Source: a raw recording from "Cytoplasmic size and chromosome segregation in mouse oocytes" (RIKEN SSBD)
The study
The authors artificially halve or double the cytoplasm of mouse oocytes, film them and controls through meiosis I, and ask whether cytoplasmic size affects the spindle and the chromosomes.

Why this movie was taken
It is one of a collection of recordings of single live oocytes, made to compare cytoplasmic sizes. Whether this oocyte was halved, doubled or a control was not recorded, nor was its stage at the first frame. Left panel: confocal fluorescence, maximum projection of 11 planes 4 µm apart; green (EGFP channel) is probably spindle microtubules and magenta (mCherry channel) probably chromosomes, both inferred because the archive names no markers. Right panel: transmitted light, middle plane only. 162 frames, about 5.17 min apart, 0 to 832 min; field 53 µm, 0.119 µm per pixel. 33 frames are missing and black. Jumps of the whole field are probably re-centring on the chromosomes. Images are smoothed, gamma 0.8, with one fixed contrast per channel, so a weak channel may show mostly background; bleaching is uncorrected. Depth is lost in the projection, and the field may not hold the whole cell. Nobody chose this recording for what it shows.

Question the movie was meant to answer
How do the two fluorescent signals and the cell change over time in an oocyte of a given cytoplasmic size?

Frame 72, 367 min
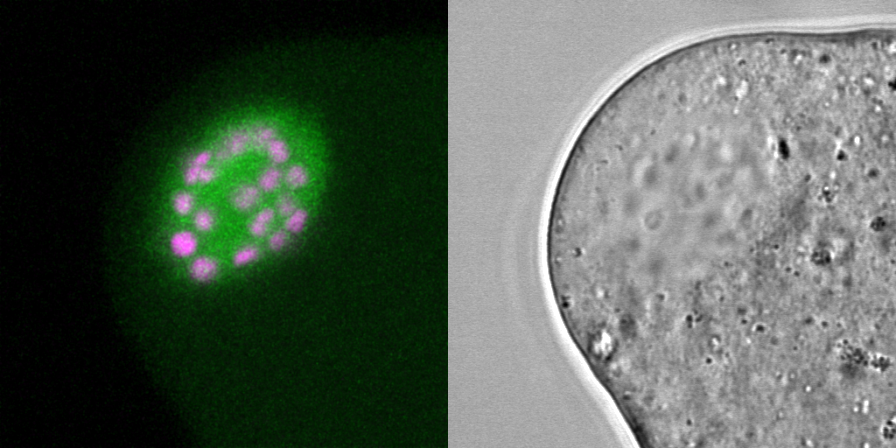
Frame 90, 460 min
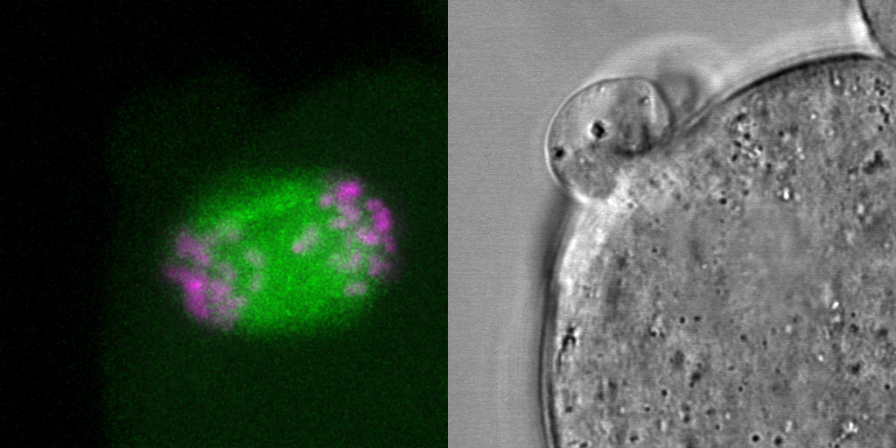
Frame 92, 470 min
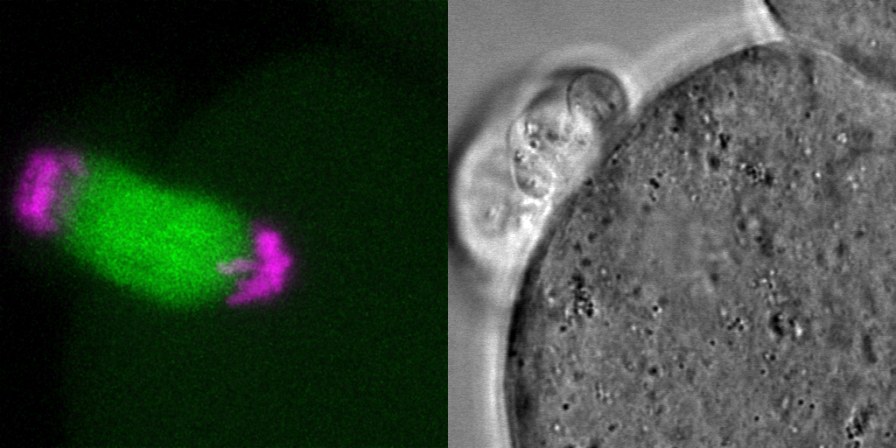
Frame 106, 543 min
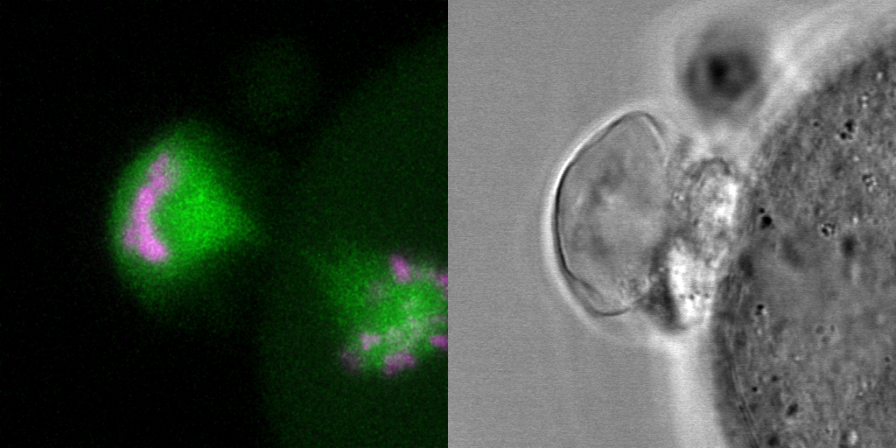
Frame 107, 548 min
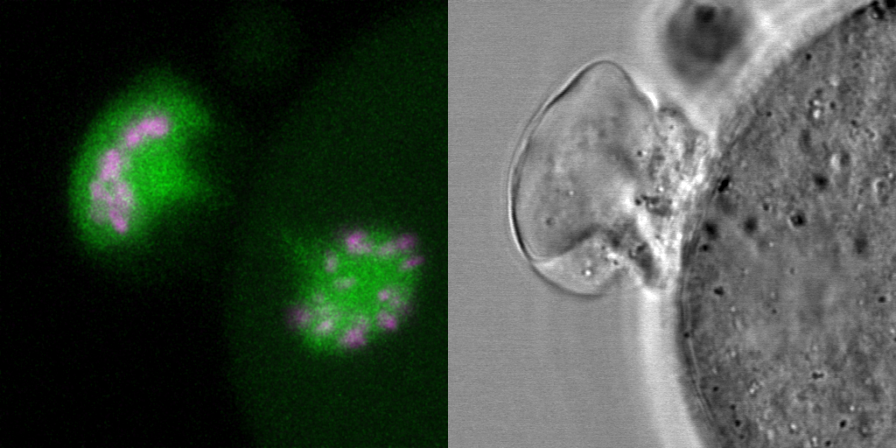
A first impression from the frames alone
Side-on meiosis I spindle may break symmetry like a meiosis II spindle: two competing protrusions, then rotation. Seen: the spindle lies side-on to the cortex until 450 min. By 460 min homologs are apart, the axis has swung about 40°, and a rounded protrusion with faint EGFP but no chromosomes stands beside it. By 470 min the axis has swung another 35–40°, and a second bulge carries one chromosome set. The first protrusion shrinks into small spheres. Established: mouse meiosis I spindles usually reach the cortex end-on, while parallel meiosis II spindles rotate in anaphase, with protrusions forming near both chromatid sets until one wins. Inference: both homolog sets may have signalled to the cortex here, so the first 'bleb' would be the losing protrusion, pinched off as anucleate fragments. Cell rounding at the same time could also turn the spindle passively.

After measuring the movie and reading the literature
Egg's first division: two bulges, one wins
In three of three filmed mouse egg cells that reached their first division, two bulges appeared as the chromosomes parted and only one lasted as the polar body, but a bulge clearly sitting over each chromosome set, as known for the second division, was seen in only one of them.

Three tests that the claim needs could not be run: depth of each chromosome set (only projections exist), an end-on anaphase as control (none in the four movies), and any actin, Cdc42 or Ran readout. In this movie the one distance test available came out against the simplest reading.

A mouse oocyte normally sends its first meiotic spindle to the cortex pole-first. In meiosis II the spindle lies parallel; at anaphase a bulge rises over each chromatid set, the spindle swings round, one bulge becomes the polar body and the other collapses (PMC8448345). The reader suggested the same here in meiosis I.

The observation holds. In every readable frame from 60 to 88 the spindle is side-on in projection, 73-90 degrees from the nearest-edge direction. The axis then turns about 83 degrees in 26 minutes. Against a circle fitted to the cell body it goes from 82 degrees off radial at frame 88 to 10 at frame 92 and about 5 afterwards; fits at frames 90-91 are weak. A chromosome-free lobe is present at frame 90, before the bulge that holds a chromosome set at frame 92, and appears to end as small spheres. Frame 89 is missing, so its start is unseen.

The interpretation is only partly supported. The first lobe is nearer the set later extruded than the set that stays (20.5 against 27.2 um, then 9.2 against 24.6). It may be a losing protrusion or simply a bleb. No plate is seen before anaphase, so the spindle may have been tilted.

A sister movie makes the case better. In L17 the plate is edge-on at frame 107; ten minutes later two lobes stand side by side, one over each homolog set, with a cleft at the midzone. One lobe shrinks within about 15 minutes and its homologs stay inside. Its in-image rotation is only about 22 degrees. L14 shows two lobes and one survives, but black frames hide which set is kept. L47 never reaches anaphase. So two lobes are seen in 3 of 3 anaphases; one lobe per set is clear in 1 of 3. Because transmitted light is one plane and fluorescence a maximum projection, the overlay could mislead in all three.

Most of this is known in kind. Wei et al. describe non-perpendicular meiosis I spindles, early furrowing beside a nearby midzone and asymmetric division when one pole anchors, and cite parallel meiosis I spindles rotating by 90 degrees (PMC6168559). What may be new is the paired bulges in meiosis I; neither the source paper nor that earlier report was readable. The cause is untested. L17 is the recording to follow up with raw z-stacks.

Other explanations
1. General anaphase blebbing or a lobed single polar body (about 40% for the main movie). For: several lobes, a second out-of-focus sphere, continued deformation of the polar body, first lobe nearer the extruded set. Against: in L17 the two lobes sit one over each set.
2. Projection or tilt (about 25% as main cause of the apparent rotation). For: no visible plate, chromosomes spread over the whole oval, chromosome-pair axis inconsistent. Against: the spindle surface lies only a few um from the projected edge, and after frame 92 the axis and the radial direction coincide within 10 degrees in the image. Projection could also create the lobe-over-set overlay: fluorescence is a maximum projection and transmitted light a single plane, so depth agreement is not shown in any of the three movies.
3. Passive turning or rounding of the cell. The outline changes from a blunt corner to a circle. Rotation-scanned granule matching failed at the key steps and on several quiet control pairs, so local passive deformation is untested. The change from 82 to about 5 degrees relative to the cell's own radius argues against rigid whole-cell rotation alone.
4. Manipulation or absence of a zona leaving bulges unconfined: no zona is visible in these images; likely contributor, untested.

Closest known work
NEAREST: PMC6168559 (opened), Wei et al. 2018, mouse meiosis I. Same: non-perpendicular spindles (>10 degrees) occur in untreated oocytes, a near-cortex midzone furrows the adjacent cortex early, and in 13 oocytes one pole anchored and protrusion gave asymmetric division (Fig. 8d, f by caption). It cites Elbaz et al. 2010 (not opened) for a parallel meiosis I spindle that rotates 90 degrees after anaphase, akin to meiosis II. Left as new: two lobes in the same meiosis I anaphase, one lasting; the passages read describe two empty protrusions only for meiosis II.
PMC8448345 (opened), meiosis II: two protrusions over the DNA clusters, central invagination, rotation, collapse of the losing protrusion. Same sequence, other division.
PMC3179692 (opened), meiosis II: cap protrusion plus unilateral midzone furrow rotate the spindle.
PMC3690527 (opened): two Cdc42-GTP protrusions in anaphase II; in anaphase I a cap over segregated homologs.
PMC7341875 (opened, keyword passages only): post-anaphase spindle migration in meiosis I; nothing found on twin protrusions.

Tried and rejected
- Granule matching over -90 to 90 degrees to separate spindle turning from cell turning: no reliable peak at frames 88-93 and failure on several quiet control pairs, so cannot tell.
- Angle to the nearest cell edge after frame 90: misleading because the bulges and cleft become the nearest edge; it stays at 59-90 degrees there, so it was replaced by a fitted body circle.
- Two-cluster axis before anaphase: meaningless while sets are unseparated; the spindle's own axis was used.
- L47 as a negative control: no anaphase of the tracked cell in the recording.
- L17's spindle-to-edge angle: output was cut off, so its side-on start rests on appearance.
- 3D set-to-cortex distances: impossible from projections.

